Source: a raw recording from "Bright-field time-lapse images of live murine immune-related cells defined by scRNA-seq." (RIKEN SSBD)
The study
The depositors filmed single live mouse cells without labels, then isolated each with an automated cell picker and profiled it by single-cell RNA sequencing, which gave its type. One set covers three cell lines (T cell, leukemia, hematopoietic progenitor), the other primary blood CD4+ T, CD8+ T and B cells.

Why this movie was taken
It is one of many in a collection pairing bright-field movies with sequencing-defined cell types, and was not chosen for a particular event. The profiled cell was typed as the hematopoietic progenitor line; the lines were imaged as a mixture (inferred from the file name). No treatment or stimulus is recorded; medium, temperature and substrate are unknown. Greyscale transmitted light, Nikon Ti2-E, 20x objective, one focal plane; brightness is optical contrast and depends on focus, not a reporter. 30 frames, 1 min apart, 0 to 29 min. The 32 x 32 µm crop appears re-centred on the cell in each frame (inferred), so travel across the dish cannot be read and neighbours may shift. Any other cell in view is of unknown type. Frames were enlarged 4x (0.08 µm per pixel as shown), with one fixed contrast and no averaging.

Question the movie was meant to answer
No specific question is recorded for this movie; what do the cell's shape, outline and internal texture look like over 29 min, and do they change?

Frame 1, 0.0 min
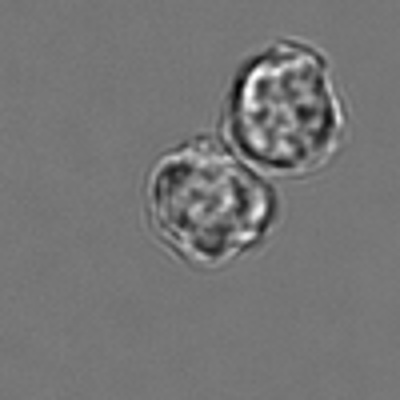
The profiled cell, near the centre of the view, is a mouse blood progenitor of a cultured line, resting against a neighbour of unknown type. In other work, such progenitors keep a large nucleus in a thin layer of cytoplasm, and an actin-myosin cortex under the membrane holds them nearly round. Where that cortex contracts, loosens or polymerises new actin, the surface can ruffle, bleb or push out a protrusion within minutes. With no stimulus recorded, the movie probes this spontaneous behaviour: whether shape, outline and internal texture hold steady over 29 min, in a cell whose identity comes from its RNA.

At the start the progenitor is compact and about 10 µm across, with an intact edge and no long protrusion or cleavage furrow. Its outline is not a perfect circle: it flattens along the neighbour, tapers on the far side, and carries a small bump beside the contact, probably a ruffle or small bleb. The mottled interior reflects refractive differences among nucleus, organelles and vesicles, but without labels the nuclear border cannot be assigned. The two cells may be adhering, be recently divided sisters, or simply have settled together; one frame cannot decide. The neighbour's stronger contrast may only reflect a different focal height.

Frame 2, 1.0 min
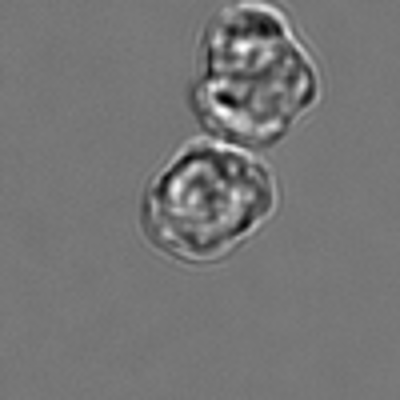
The pair is on the move, and the progenitor's surface has changed within a minute while its size holds at about 10 µm. Against the faint background pattern, which is probably fixed to the dish, the two cells have travelled about 8 µm together, almost one cell diameter. Crawling or passive drift could do this. If a cell this size rolled that far without slipping it would turn by roughly 90°, so rolling alone could explain why the internal mottling is rearranged throughout.

The small bump beside the contact is gone and the tapered far side has become a broad curve, leaving a slightly oblong outline. Loss of the bump fits a ruffle or bleb pulled back as the actin-myosin cortex re-formed beneath it, but rolling could equally have turned it out of view.

The neighbour changes more: its smooth oval becomes lobed, with a shoulder on one flank and a notch on the other, suggesting uneven cortical tension or a turned profile. It has pivoted nearly 20° around the progenitor, and the two still touch over a slightly shorter stretch. That allows some adhesion but does not rule out chance contact during shared travel, and neither cell shows a recognisable cleavage furrow.

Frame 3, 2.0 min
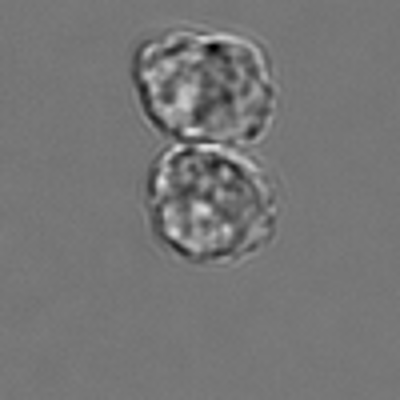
The progenitor has probably pushed out a shallow protrusion on one flank, away from the neighbour. A pale, thin crescent, roughly 1-1.5 µm deep, now lies outside a curved inner boundary, while the rest of the cell has rounded up and its overall width stays near 10 µm. A bleb, where membrane lifts off the cortex, or a thin actin-driven ruffle could each form within this minute. The inner arc could be the old cortex or the edge of the dense, organelle-filled body or nucleus, and rolling could also have brought an existing fold into profile. The interior has again been reshuffled, so rotation or focal change remains likely.

The neighbour has lost its deep notch and shoulder and become broader and smoother, with a small bump on its far side, so its lobes were transient or turned out of view. It has swung around the progenitor again yet stays in contact, which modestly strengthens the case for adhesion.

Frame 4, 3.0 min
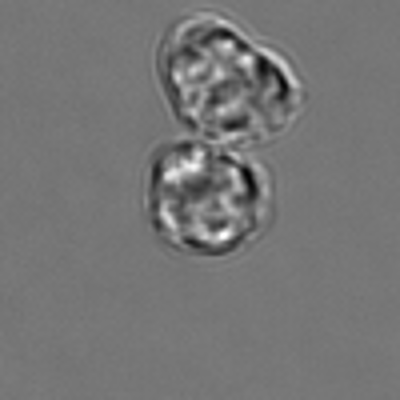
The progenitor's thin surface protrusion has lasted into a second frame and now lies closer to the contact. The pale crescent, still about 1-1.5 µm deep, has left the flank facing away from the neighbour and now follows the adjacent side as a smoother rim outside a sharper inner boundary. Its persistence makes a brief focus artefact less likely. It could be a ruffle or bleb spreading sideways while the cortex re-forms behind it, or a fixed fold carried round as the cell rolls. The reshuffled interior leaves rolling plausible. Cell width stays near 10 µm, and the outline is slightly squarer.

The neighbour has reshaped more, becoming roughly pear-shaped, with a paler lobe on one side and a shallow indentation beside it. This lobe probably holds organelle-poor cytoplasm pushed out by cortical contraction. Because the indentation is one-sided, it is weak evidence for a cleavage furrow. The cells still touch, but over a narrower stretch, so any adhesion allows them to pivot.

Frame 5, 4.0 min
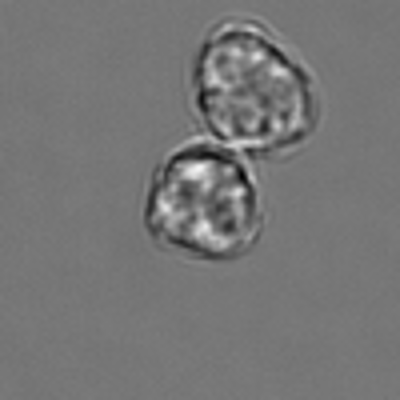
The progenitor has drawn in most of its shallow protrusion. The wide, pale rim beside the contact has shrunk to a thin sliver low on that flank, and the cell edge there now sits close against the dense body. Lasting about two minutes before receding fits a bleb or ruffle retracted as cortical actin-myosin re-formed, though rolling could have turned it out of profile. A small step with a narrow outer layer now marks the opposite flank, possibly a new fold or the same one carried round. The cell is domed toward its neighbour and flattened obliquely on the far side, still 9-10 µm across, so its surface reshapes without obvious swelling.

The neighbour has lost its side lobe and most of its indentation, becoming a compact egg shape. This reversal further weakens the cleavage-furrow reading and favours transient cortical deformation or rotation. The two cells still touch, but only over a short stretch, so any adhesion is probably confined to a small patch.

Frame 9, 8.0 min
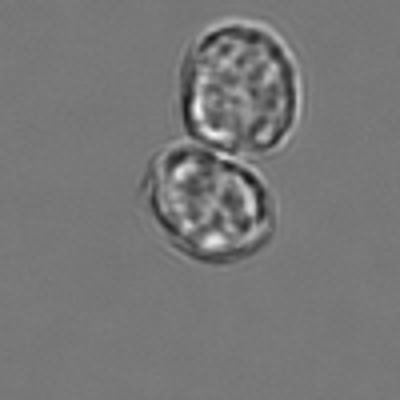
The two cells keep travelling together at about 8-10 µm/min relative to the background, and the progenitor again shows a thin surface layer while its size stays about 8-10 µm. It smooths into a broad oval by 5 min, then shows a shallow rim near the contact at 6-7 min. By 8 min a curved layer lies outside the dense body on the far side and one flank, with a small flap at the edge. Repeated local ruffling or blebbing would do this, with the cortex re-forming beneath lifted membrane. At this travel speed, though, a rolling cell would present a new side every minute, so peripheral cytoplasm seen from new angles is at least as likely.

The neighbour changes more: its edge crinkles at 5 min, it looks broader at 6-7 min, then it returns to a smooth oval. Transient ruffling and flattening would explain this, though focus may exaggerate the broadening.

The contact widens, most clearly at 6 min, and persists while the pair axis swings back and forth by about 20°. This fits adhesion, but two cells carried at the same velocity could also stay side by side without it. The earlier small-patch reading holds only for that moment.

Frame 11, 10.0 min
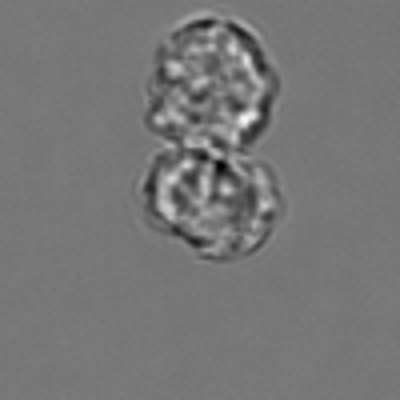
The progenitor is deforming unevenly rather than spreading or swelling: by 9 min it is a broad oval with a tiny bump on its far edge, and by 10 min the bump is gone and that edge is partly flattened beside a rounded bulge. A bump this brief fits a small bleb or ruffle, though rolling could also hide it, since the pair still travels about 8.5 µm/min. The cell stays about 9-11 µm across.

The peripheral layer now looks wider and grainy on one flank, outside a rounded inner body. That grain suggests cytoplasm containing small organelles, not just an empty membrane fold, and slightly favours the view that some earlier rims were peripheral cytoplasm seen from changing angles. The inner body could be the nucleus, but its border remains unproven.

The neighbour changes from a smooth oval to a broader, uneven outline with small bumps on both flanks, consistent with renewed cortical ruffling. Both cells stay in contact while reshaping and moving, which fits adhesion, though shared drift would also keep them together; the waist between them is the boundary of two existing cells, not evidence of division.

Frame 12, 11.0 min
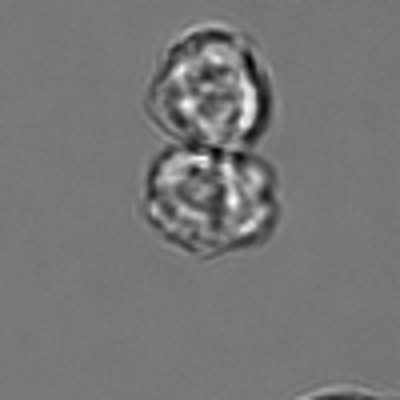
The progenitor's cortex is now unevenly tense, so the cell has become angular without growing. Its far side, a rounded bulge beside a flat edge a minute ago, has drawn into a blunt point between two straighter sides, and one flank has gained a shallow notch between two low lobes. Its width stays near 10 µm. Local actin-myosin contraction could flatten some stretches and leave others bulging, though rolling could also bring ridges into profile.

The wide grainy layer around a rounded body is no longer distinct. Instead, a linear boundary runs inward from the contact, perhaps a surface fold or nuclear edge. No matching indentation meets it on the far side, so it is not evidence of division.

The neighbour looks slightly smaller and narrows toward its far end, with a thin, pale lobe on one flank, consistent with ruffling or blebbing; a focus change may contribute to the apparent shrinkage. The pair remains in contact through this reshaping. The edge of a third cell has entered view about 13 µm from the progenitor, on the side toward which the pair is travelling. The pair has just covered 9-10 µm against the background, so it may be overtaking that cell.

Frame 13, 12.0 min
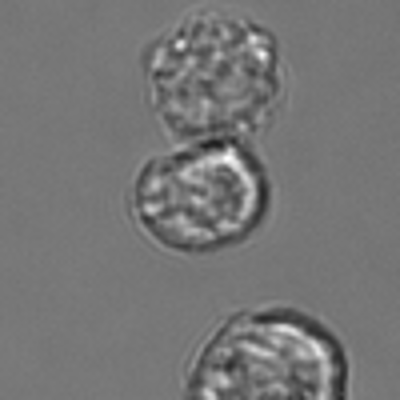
The progenitor's cortex has relaxed its uneven tension: the blunt far point and flank notch are gone, leaving a smooth, egg-shaped outline still about 10 µm across. The linear boundary running in from the contact has also vanished, fitting a transient surface fold rather than a fixed structure, though rolling could hide it. The side facing the neighbour now slopes inward slightly, so the pair meets over a shorter stretch.

The neighbour changes abruptly, losing its strong rim for a knobbly edge and fine granularity throughout. It may have flattened, blebbed or moved closer to best focus, where transparent cells lose contrast. Loss of membrane integrity could also lower its contrast, but one frame cannot establish death.

The third cell's gap to the progenitor has shrunk from roughly 13 to 6 µm. The third cell has stayed within about a micrometre of its place against the background while the pair moved about 8 µm, so it is the pair that is closing the gap. A well-attached cell lying in the path of two loosely held ones would explain this.

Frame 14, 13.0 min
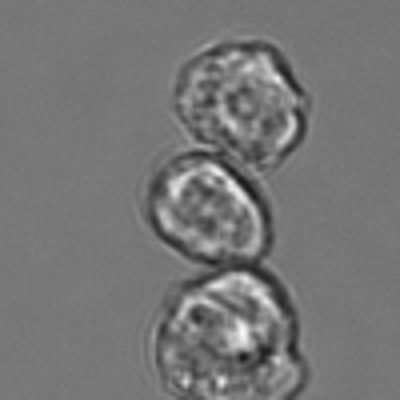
The progenitor has run into the third cell and now sits between two cells. The gap went from about 13 to 6 to 0 µm in two minutes because the pair kept travelling, while the third cell, about 12 µm across, stayed in place. The pair covered only about 6 µm in this last minute, so the obstacle may already be slowing it. In other work, T cells crawl on adhesive substrate at about 15 µm/min (PMC3153890), so the speed alone does not separate crawling from drift. Neither member of the pair shows a lasting leading edge, which favours drift. The new contact is a short stretch where the two edges merge, so whether the cells adhere depends on how long it lasts.

The progenitor stays smooth and about 10-11 by 8-9 µm, but its long axis has swung by tens of degrees. The line joining the pair turned only about 10°, so most of this is the progenitor rotating or reshaping by itself.

The neighbour has regained its sharp rim and now has an angular edge with a flank notch. This reversal makes membrane rupture at 12 min unlikely and favours a focus change or brief flattening. The stationary cell bears a rounded side lobe, perhaps a bleb or protrusion, but it is not crawling.

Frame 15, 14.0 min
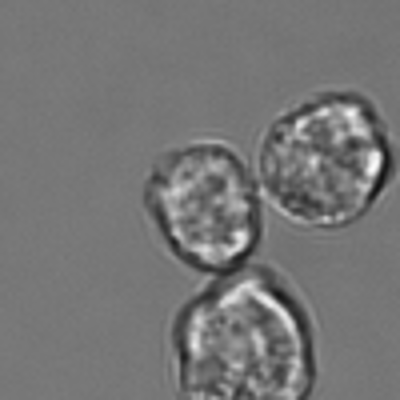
The progenitor has been stopped by the third cell, and the neighbour is being carried past it. After travelling 8-10 µm/min for most of the movie, the progenitor is displaced only about 3 µm, slightly backward, whereas the neighbour moves on about 6 µm and swings roughly 55° around it. The third cell has not moved. The progenitor's long axis turned by tens of degrees the same way, so part of the swing is the pair pivoting about the obstacle as one body.

The older attachment also loosens: the neighbour now meets the progenitor's flank at a point at most, with a sliver of medium beside it, and their centres have moved from about 9 to 10 µm apart. Any adhesion between them is therefore weak enough to slide or peel within a minute. The neighbour has rounded up and lost its notch, which fits a relaxing cortex or simple rolling.

The progenitor, still about 10 by 9 µm, has a new thin, pale flap on the flank facing away from the neighbour, probably another ruffle or small bleb. The third cell keeps its short contact, which could be sticking or the push of the arriving pair. Its end is peaked beneath a pale cap, perhaps a thin protrusion or overlapping edges.

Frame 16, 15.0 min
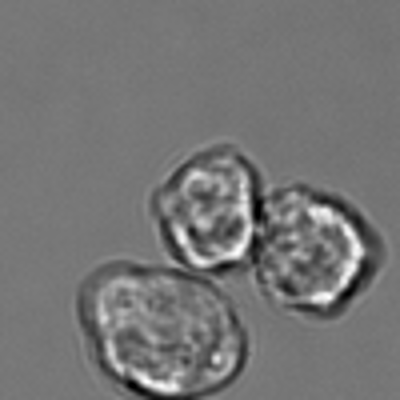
The pair is working its way round the stationary third cell. The progenitor has resumed moving, about 7 µm in this minute, and has shifted some 35° around the third cell's edge while still touching it. The neighbour, on the open side, went about 10 µm and swung a further 40° around the progenitor. Because the third cell again stays in place against the background, the apparent matched swing of both partners is the progenitor passing it. Flow or the pair's own traction, pushing past a fixed cell, would produce this turn.

The older contact has re-formed rather than parted. The progenitor has gone from meeting the neighbour at a point to pressing against it along about 4-5 µm, with their centres back to roughly 9 µm apart. The loosening at 14 min was therefore temporary, and weak, reversible adhesion is again the better reading, although compression between cells could also flatten this face.

The progenitor keeps its size but becomes angular, with a straight side at the contact and a peaked upper end. Its flap has shrunk to a small bump, probably through retraction or rolling. The third cell, now almost wholly visible, is an oval about 13 by 10 µm with a pale layer at its outer end, possibly a ruffle or thin peripheral cytoplasm.

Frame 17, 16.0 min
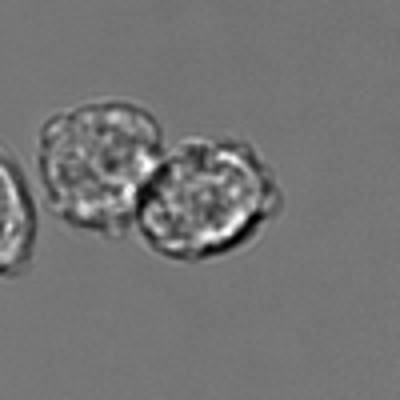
The pair has slid clear of the third cell and moves on at full speed, about 10 µm in this minute, leaving that cell where it was. Its contact with the progenitor, which lasted about three minutes, was thus a collision in passing, too weak to hold the pair. A gap of about 1.5 µm now separates it from the nearer cell of the pair.

The cell in the centre of view has changed. If the target were unchanged, the progenitor must have moved about 19 µm and its neighbour only 3 µm, swinging about 180° and slipping in next to the third cell. If the re-centring jumped to the neighbour, both cells moved 10 µm in the direction they have kept all along. The jump is therefore much more likely, leaving the progenitor in the middle, as before.

On that reading the pair barely turned and kept a contact of about 5-6 µm, which favours reversible adhesion over chance touching. The progenitor has lost its angular shape and broadened to about 10 µm, with a small side lobe and a basal nub. The neighbour, now oval, bears a bump at its far end. These are probably blebs or ruffles, with cortical relaxation or rolling contributing.

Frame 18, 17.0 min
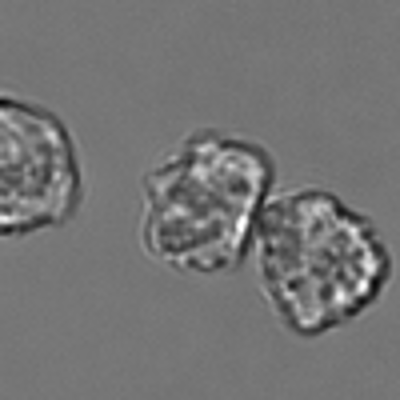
The pair keeps travelling at about 9 µm/min and draws away from the stationary third cell, whose gap widens to about 5-6 µm. The middle cell of the three is again at the centre of view. It and its neighbour moved about 8.5 and 10 µm along the usual course if re-centring has simply returned to it, whereas an unchanged target would need 18 and 5 µm. This middle cell is therefore very probably the profiled progenitor.

Its contact with the neighbour is loosening: the joined stretch has shrunk from about 5 µm to 2-3 µm and their centres have moved from roughly 9 to 10 µm apart, with a pivot of about 10°. That fits weak adhesion peeling back, possibly helped by reshaping on both sides.

The progenitor's outline is now markedly uneven at about 10-11 µm, with a peak, a pale cap and a thin rim away from the contact, and a nearly straight face toward it. Several ruffles or blebs at once probably reflect uneven cortical tension, though rolling may expose existing folds. The neighbour has become angular and knobbly, so its cortex is remodelling too or it has turned.

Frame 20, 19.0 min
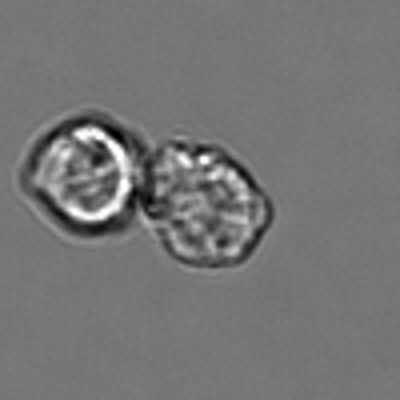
The progenitor's uneven cortex has probably relaxed and regained more uniform tension. By 18 min its peak and cap are gone, leaving a nearly round cell about 9-10 µm across with a thin residual flap opposite the contact; by 19 min only a blunt point remains there. This retraction fits short-lived ruffles or blebs, though rolling may hide folds. Its much stronger rim could reflect a rounder, taller body, but also a change in focal height, so it does not establish mitotic rounding.

Re-centring has probably jumped to the neighbour again at 19 min: otherwise the pair would have to swing almost 180° in a minute. On this reading, the progenitor is the strongly rimmed cell and the pair turned only 10-15°. Their joined stretch is little changed over these two minutes and their centres stay near 10 µm apart, so the earlier peeling went no further, as weak adhesion would allow.

The neighbour goes from an elongated oval of about 12 µm to a more compact, granular body with a small far-side bump. The pair covers about 8 µm by 18 min, so the gap to the stationary third cell widens to about 11 µm before that cell leaves view.

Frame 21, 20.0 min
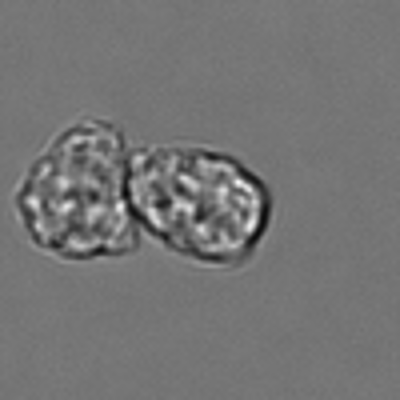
The progenitor, taken as the off-centre cell since 19 min, has lost its rounded form as its cortex becomes uneven again. Its smooth outline gives way to a blunt lobe with a thin, pale cap and, at the other end of its contact side, a small pale flap; it now measures about 10 by 11 µm. New ruffles or blebs would explain both, though rolling could expose existing folds. Its strong rim has given way to a granular interior in one minute. That argues against mitotic rounding and favours flattening or a change in focal height.

The neighbour lengthens from nearly round to an oval of about 12 by 8 µm, and its far-side bump disappears, so its cortex is probably remodelling or it is rolling.

The contact widens from about 4 to 5 µm, and the progenitor's face there is straighter. With centres still about 10 µm apart and the pair turning less than 10°, this further supports reversible adhesion, with partial flattening against each other.

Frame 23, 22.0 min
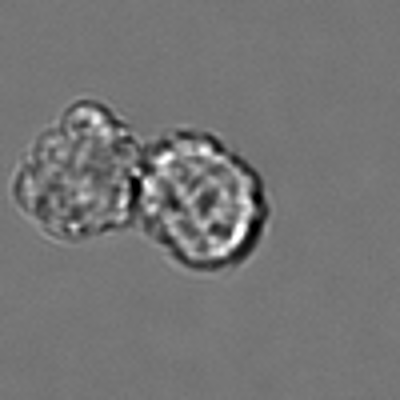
The progenitor, still taken as the off-centre cell, is concentrating its surface activity at one site. Its blunt, capped lobe becomes a broad shoulder under a thick crescent at 21 min, then by 22 min a sharply outlined knob about 3-4 µm wide. The knob's round form and narrow base suggest a bleb inflated by cortical pressure, and its mottled content suggests cytoplasm has entered it. A constricted lobe remains possible, as does a fold turned into profile, because the pair still travels 9-10 µm/min. The small flap at the contact is gone by 21 min, while the cell stays about 10-11 µm across.

The neighbour rounds up from about 12 by 8 to 10-11 µm, mostly within the first minute. By 22 min it has a strong, bumpy rim, while the progenitor's rim changes little and its interior loses some contrast. A uniform focus shift would not split the pair this way, so the cells probably changed shape or height separately.

The contact persists with little pivoting and centres about 10 µm apart, so weak adhesion tolerates remodelling on both sides.

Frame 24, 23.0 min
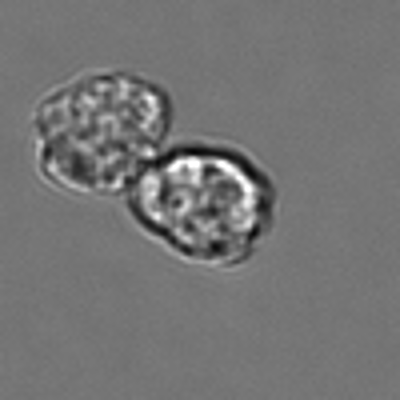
The progenitor, still taken as the off-centre cell, has lost its bleb-like knob within a minute. A broad, smooth shoulder has replaced it, and the cell is now a rounded body about 10 µm across. In other cells, a bleb expands for about 10-30 s and is drawn back over 1-2 min once a cortex re-forms inside it (PMC4632591), so retraction within a single minute is possible but quick. The cell also travelled about 8 µm in this minute and its interior looks reshuffled, so a lobe rolled out of profile is just as possible. A shallow notch now marks the flank away from the contact, probably a small fold; no clear furrow crosses the cell from it.

The neighbour lengthens from about 10-11 µm and nearly round to an oval of roughly 11.5 by 9 µm, its bumpy edge smoothing, with a thin layer at its far end that may be a new ruffle.

The pair pivots just over 20°, while the joined stretch is about as long as before and the centres stay roughly 10 µm apart. The contact therefore holds while the pair turns, as expected for weak adhesion, and turning nearly as one body would not require it to peel.

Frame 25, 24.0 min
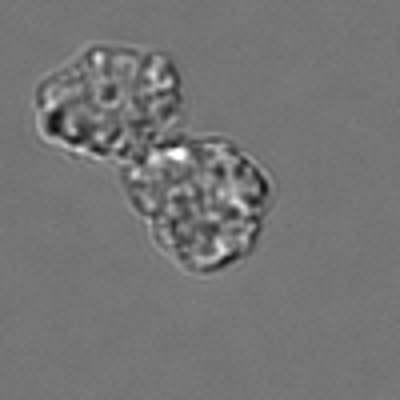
The neighbour has probably flattened, tilted or settled within a minute. Its strong rim gives way to a granular interior and a scalloped edge, but its outline grows by no more than about 10%, so a change of height or a roll onto another side could suffice without true spreading. A step with a thin outer layer on one flank suggests a ruffle or low bleb. The progenitor, still taken as the off-centre cell, shows no matching change in contrast, so a uniform focus shift is unlikely.

The progenitor has become angular again at about 11.5 by 9 µm. The flank notch is gone, a straight side has formed away from the contact, and a rounded lobe about 3 µm wide now bulges on the opposite flank. The line bordering this lobe does not clearly cross the cell, so it fits a fold or bleb better than a cleavage furrow.

The cells still touch along about 4-5 µm, much as before, although the centres move from about 10 to 10.5 µm apart and the pair pivots about 12°. Both cells reach toward the contact as they separate slightly, which fits adhesion being pulled, but the contact itself does not strengthen.

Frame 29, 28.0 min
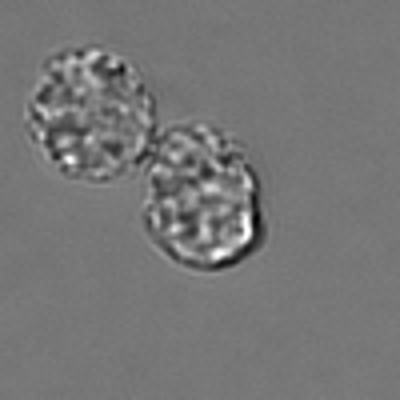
The two cells diverge: the progenitor, still taken as the off-centre cell, settles into a rounded form, while its neighbour's cortex seems to constrict and then let go. The progenitor's angular outline gives way to low lobes at 25 min and small pale flaps at both ends at 26 min. By 27-28 min it is nearly circular, about 10-10.5 µm across, with a finely granular interior. Its blebs or ruffles have probably retracted as cortical tension evened out, though rolling or focus may contribute.

The neighbour forms a lobe at the contact, then at 27 min notches on both flanks joined by an internal boundary, plus a separate side lobe. This could resemble a furrow, but a minute later the cell is a single oval of about 11.5 by 9.5 µm. Such rapid reversal favours transient cortical constriction or folding over cytokinesis, and as the pair travels 7-11 µm/min a fold may simply have turned in and out of view.

The joined stretch holds fairly steady until 27 min, then drops to about 2 µm at 28 min as the centres move from 10 to 11 µm apart. Adhesion between the cells therefore remains weak and can partly peel within a minute.

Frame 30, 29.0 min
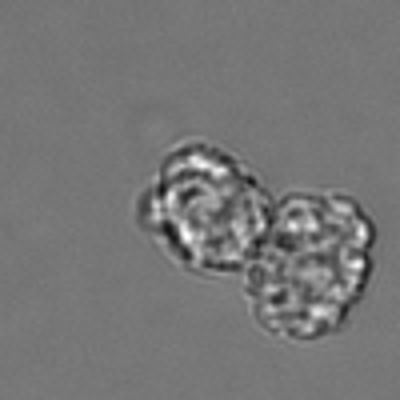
The cell now in the centre is very probably the progenitor again, its cortex uneven once more after its brief rounding. If re-centring has returned to it, both cells moved 10-11 µm along their usual course and the pair turned about 11°. An unchanged target would need one cell to jump about 21 µm while the other stayed put. The central cell is also clearly the smaller of the two, as the progenitor has usually been. Its strong rim and far-side bump resemble the neighbour's a minute ago, but such features change from minute to minute.

On this reading, the progenitor goes from nearly circular to an oval of about 10 by 8.5 µm, with a thick crescent over one end and a smooth, pale lobe about 2 µm deep away from the contact, probably a bleb poor in organelles. The neighbour becomes scalloped and lobed, about 10 by 11.5 µm. The joined stretch widens from about 2 to 5 µm and the centres draw from about 11 to under 10 µm apart, which supports reversible adhesion.

Over 29 min the pair's shapes, outlines and textures keep changing as they travel, without sustained growth or a completed division; the rounding at 27-28 min was a pause, not settling.

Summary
The progenitor and its neighbour travel together, at about 8 µm/min relative to the faint background pattern and some 140 µm in the first 18 min, on a nearly straight course. Neither cell keeps a leading edge, so drift of loosely held cells is more likely than crawling. In that time the progenitor's outline changes every minute while its size stays near 8-11.5 µm: a bump vanishes by 1 min, a thin rim comes and goes at 2-8 min, the outline turns angular at 11 min and smooth at 12 min, a knob at 22 min is gone at 23 min, rounding at 27-28 min is brief, and a pale lobe is present at 29 min. In other work, an actin-myosin cortex produces such blebs and ruffles, but cells moving this far may also roll and show new sides.

A third, stationary cell lies in the way. The pair reaches it at 13 min, the progenitor stalls, and the neighbour swings about 95° around it by 15 min; by 16 min the pair has slipped past. The two meet at only a point at 14 min but rejoin and still touch at 29 min, suggesting weak, reversible adhesion. Re-centring jumped to the neighbour at 16 min and back at 17 min, and probably again from 19 to 28 min with a return at 29 min.

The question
The movie partly answers the question. The progenitor is compact and roughly round to oval, with shallow lobes, thin rims and short-lived angles. Shape and outline clearly change, as 0, 8, 11-12, 14 and 22-23 min show, without sustained growth, lasting polarity or completed division.

Its mottled interior is no more alike one minute apart than twelve minutes apart, so organelles cannot be followed. It is best preserved in minutes when the cell travels least, which fits rolling, but a T-line cell that hardly travels also loses its pattern this fast, so rolling is not the whole cause. The nuclear border is never certain. Identity after 16 min is inferred, though shared motion and size support it, and the neighbour remodels similarly, so dynamic shape alone does not distinguish this cell type.

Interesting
1. The pair moves steadily while the third cell stays put. An isolated progenitor-line cell filmed on what appears to be the same plate heads the same way from 19 min, as a common flow or tilt would cause. Confidence is high for the motion, moderate for drift. Tracer beads, or blocking actin polymerisation, would test it.

2. The pair survives a collision and near-detachment (14-15 min), whereas the third cell is left behind after about three minutes. Selective adhesion, tethered sister cells or shared drift could each explain this. Confidence is moderate for weak adhesion, low for its cause. Integrin blockade, calcium chelation and lineage tracing would help.

3. A 3-4 µm knob at 22 min is absent at 23 min. Blebs elsewhere retract over 1-2 min (PMC4632591), so a bleb is possible, but rolling could hide a lobe. Confidence is low to moderate; seconds-scale imaging of membrane and F-actin, with myosin inhibition, would decide.

4. One cell can switch between a strong rim and a granular look within a minute while its partner does not (neighbour, 23-24 min). The isolated progenitor does this too, so no neighbour is needed. Z-stacks or quantitative phase imaging would separate flattening, lifting and rolling.

